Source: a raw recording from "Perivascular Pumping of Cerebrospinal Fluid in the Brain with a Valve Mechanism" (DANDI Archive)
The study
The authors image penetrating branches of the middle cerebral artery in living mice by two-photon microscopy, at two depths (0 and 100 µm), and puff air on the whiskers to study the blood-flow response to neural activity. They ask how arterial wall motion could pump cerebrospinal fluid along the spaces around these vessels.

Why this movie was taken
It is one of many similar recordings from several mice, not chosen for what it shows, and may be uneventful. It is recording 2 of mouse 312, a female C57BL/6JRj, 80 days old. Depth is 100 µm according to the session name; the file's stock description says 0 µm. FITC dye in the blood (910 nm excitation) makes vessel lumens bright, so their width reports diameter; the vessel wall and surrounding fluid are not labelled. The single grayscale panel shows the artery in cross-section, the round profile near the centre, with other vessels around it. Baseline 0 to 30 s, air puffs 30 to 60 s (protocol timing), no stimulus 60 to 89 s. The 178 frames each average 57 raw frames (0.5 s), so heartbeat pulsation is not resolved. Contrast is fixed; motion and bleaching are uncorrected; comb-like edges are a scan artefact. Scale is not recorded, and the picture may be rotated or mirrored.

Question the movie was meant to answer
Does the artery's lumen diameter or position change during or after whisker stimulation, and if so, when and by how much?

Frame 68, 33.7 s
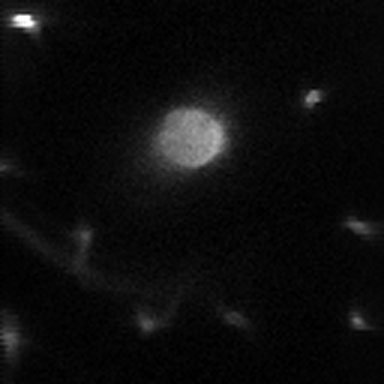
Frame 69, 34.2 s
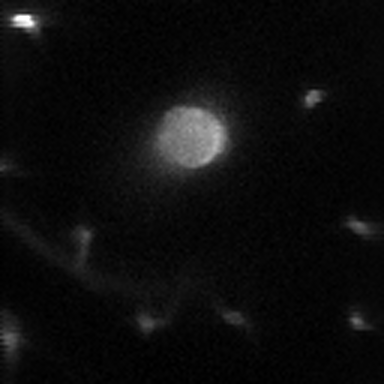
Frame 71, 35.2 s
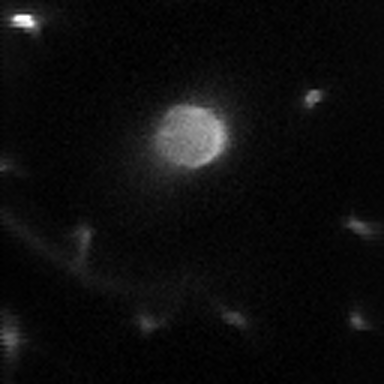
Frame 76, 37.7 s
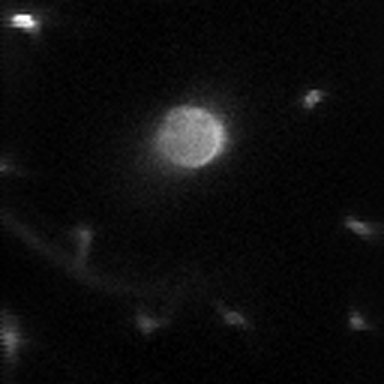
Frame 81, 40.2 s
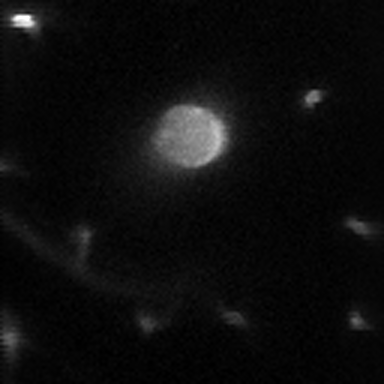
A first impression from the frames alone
Stimulus dilation is one-sided, moving the lumen centre and making the oval lumen rounder. From about 33 to 47 s the wall facing away from the oblique branch moves out and back furthest, while the wall nearest the branch stays almost fixed. The notes put the shift of the lumen centre at about 6 to 7% of the diameter, against about 1% at most for neighbouring vessels, which disfavours whole-tissue drift. Perivascular pumping is often modelled with symmetric wall motion. If this asymmetry is real, it would squeeze fluid mainly on one side and could push it around the vessel as well as along it. Guessed causes are an off-centre perivascular space, a tether or stiff contact on the branch side, or uneven smooth muscle around the ring. A tilted artery combined with a focal shift remains an alternative. The notes say another recording of this artery showed the same one-sided motion.

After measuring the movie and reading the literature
Brain artery usually widens off-centre
In three recordings of one mouse brain artery, 7 of 8 widenings moved one edge farther than the opposite edge and 1 of 8 went another way; whether the artery truly shifted sideways or the brain moved slightly through the focal plane is untested.

Two tests this finding needs cannot be run: no z-stack shows whether the brain moved through focus, and nothing labels the wall or surrounding fluid. Only the lumen's motion is established, in one artery of one mouse.

That motion is real in the image. An automatic detector found eight dilations across the three movies of this artery. In seven of eight the wall facing away from the oblique branch moved farther and the lumen centre moved broadly upward; in one of eight, at 61-65 s of the main movie, it moved down and left. Unregistered data give the same count. In the first response the far wall moved 7 px, the near wall 1 px, and the centre 3.1 px, 5-6% of the diameter; that is about one raw pixel. The near wall is not fixed: in other dilations it moves up to about 2.3 px. The claimed rounding is not supported.

Evidence against a fixed anatomical cause: the opposite event, baseline slopes of shift on radius that differ in sign between movies, and early frames of the repeat with a wider lumen but the centre lower. Across other mice the effect is weak in two and strong but of uncertain direction in one, so no general claim about penetrating arteries is made.

The cause is unresolved. Neighbouring capillaries change shape during event 1 in a pattern shared by both deeper recordings, and in the main movie this is absent in the odd event. Slight movement through focus, across a leaning or bent artery, would explain that, and in the upper plane the slide points roughly away from the out-of-focus tail. Against it, in the deeper plane the slide is about 50 degrees off the tail axis and nearly perpendicular to the lumen's long axis, and in the repeat the capillary change follows dilation rather than displacement. I put focal movement plus dilation at about 50% and true sideways displacement at about 40% (inference). Frame averaging and enlargement cannot create a seconds-long one-way shift; viewing a single optical plane can.

The nearest paper opened, PMC7441569, measured radially outward tissue displacement around dilating arterioles and noted that the fluid space can be eccentric. What remains new is the centre displacement itself. The source paper could not be opened, so it may already show this. Decisive test: fast z-stacks during dilation with perivascular fluid labelled.

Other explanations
1. True in-plane displacement (eccentric fluid space, softer tissue on one side, a bend straightening): about 40%. For: 7 of 8 dilations agree in direction, both depths; zero lag in the main movie; neighbours move about a tenth as far in event 1. Against: 1 of 8 goes the other way, baseline slopes disagree in sign, the early part of the repeat has a wider lumen with the centre down, so a fixed tether alone does not suffice. Untested: no fluid, endfoot or wall label.

2. Uneven smooth-muscle relaxation: about 5%. For: event-to-event variation. Against: smooth one-lobed profile with small second-order term (0.25 px main, 0.48 repeat). Untested: no muscle label.

3. In-plane whole-field drift or registration error: below 3%. Registered and raw data give the same 7 of 8. This does not hold for rec_16006584, where they differ.

4. Edge bias from halo or brightness: below 5%. Thresholds agree; a generic simulated halo does not hide 4 px; the bottom edge is seen to move in the late event.

5. Averaging, enlargement, clipping, bleaching: below 2%. Averaging 57 raw frames hides heartbeat and blurs fast motion but cannot create a seconds-long one-way shift; smooth 3x enlargement acts equally on all sides; lumen intensity 84-93 of 255 is unclipped. The excerpt is nearly whole (10146 of 10200 raw frames). The single optical plane, however, CAN create an apparent shift: that is the leading explanation.

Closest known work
Nearest opened: PMC7441569 (Kedarasetti 2020; passages read). Same: two-photon imaging of penetrating arterioles in awake mice, tissue displacement during dilation (radially outward, 20-80% of wall displacement; 21 vessels, 7 mice); notes that the fluid space can be eccentric. Differs: no off-centre lumen motion found in the passages read. Left as new: the lumen's centre displacement measured around the whole wall, in one artery.
PMC7771676 (passages read): rigid artery motion added to wall expansion gives more complex streamlines. Differs: simulated pial artery at heartbeat frequency.
PMC9107702 (passages read): hyperaemia model with a simple annulus; asymmetry in time, not around the wall.
PMC9941497 (passages read): line scans; expects both sides of a vessel to be positively correlated through rigid tissue motion, which is itself a reason for caution here.
PMC6242982 and PMC10849963, passages read: no side-to-side wall comparison or one-sided dilation found. PMC12567072 (passages read): valve models. PMC11291892: search result only, not opened.

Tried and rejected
First registration run diverged through a sign error and was discarded; fixed and tested. Mean brightness of capillaries as a focus marker: mixed, some step-like. Frames 2-10 of the repeat as a natural focal control: the match came from one capillary; without it the index fell from 0.78 to 0.16, so that argument was dropped. Direction in rec_16006584 not trusted, so it is not counted as support for the tilt explanation. 'Rounder lumen' rejected. Halo simulation is generic, not the true optics. Added on checking: automatic dilation detection in all six movies, registered and raw.

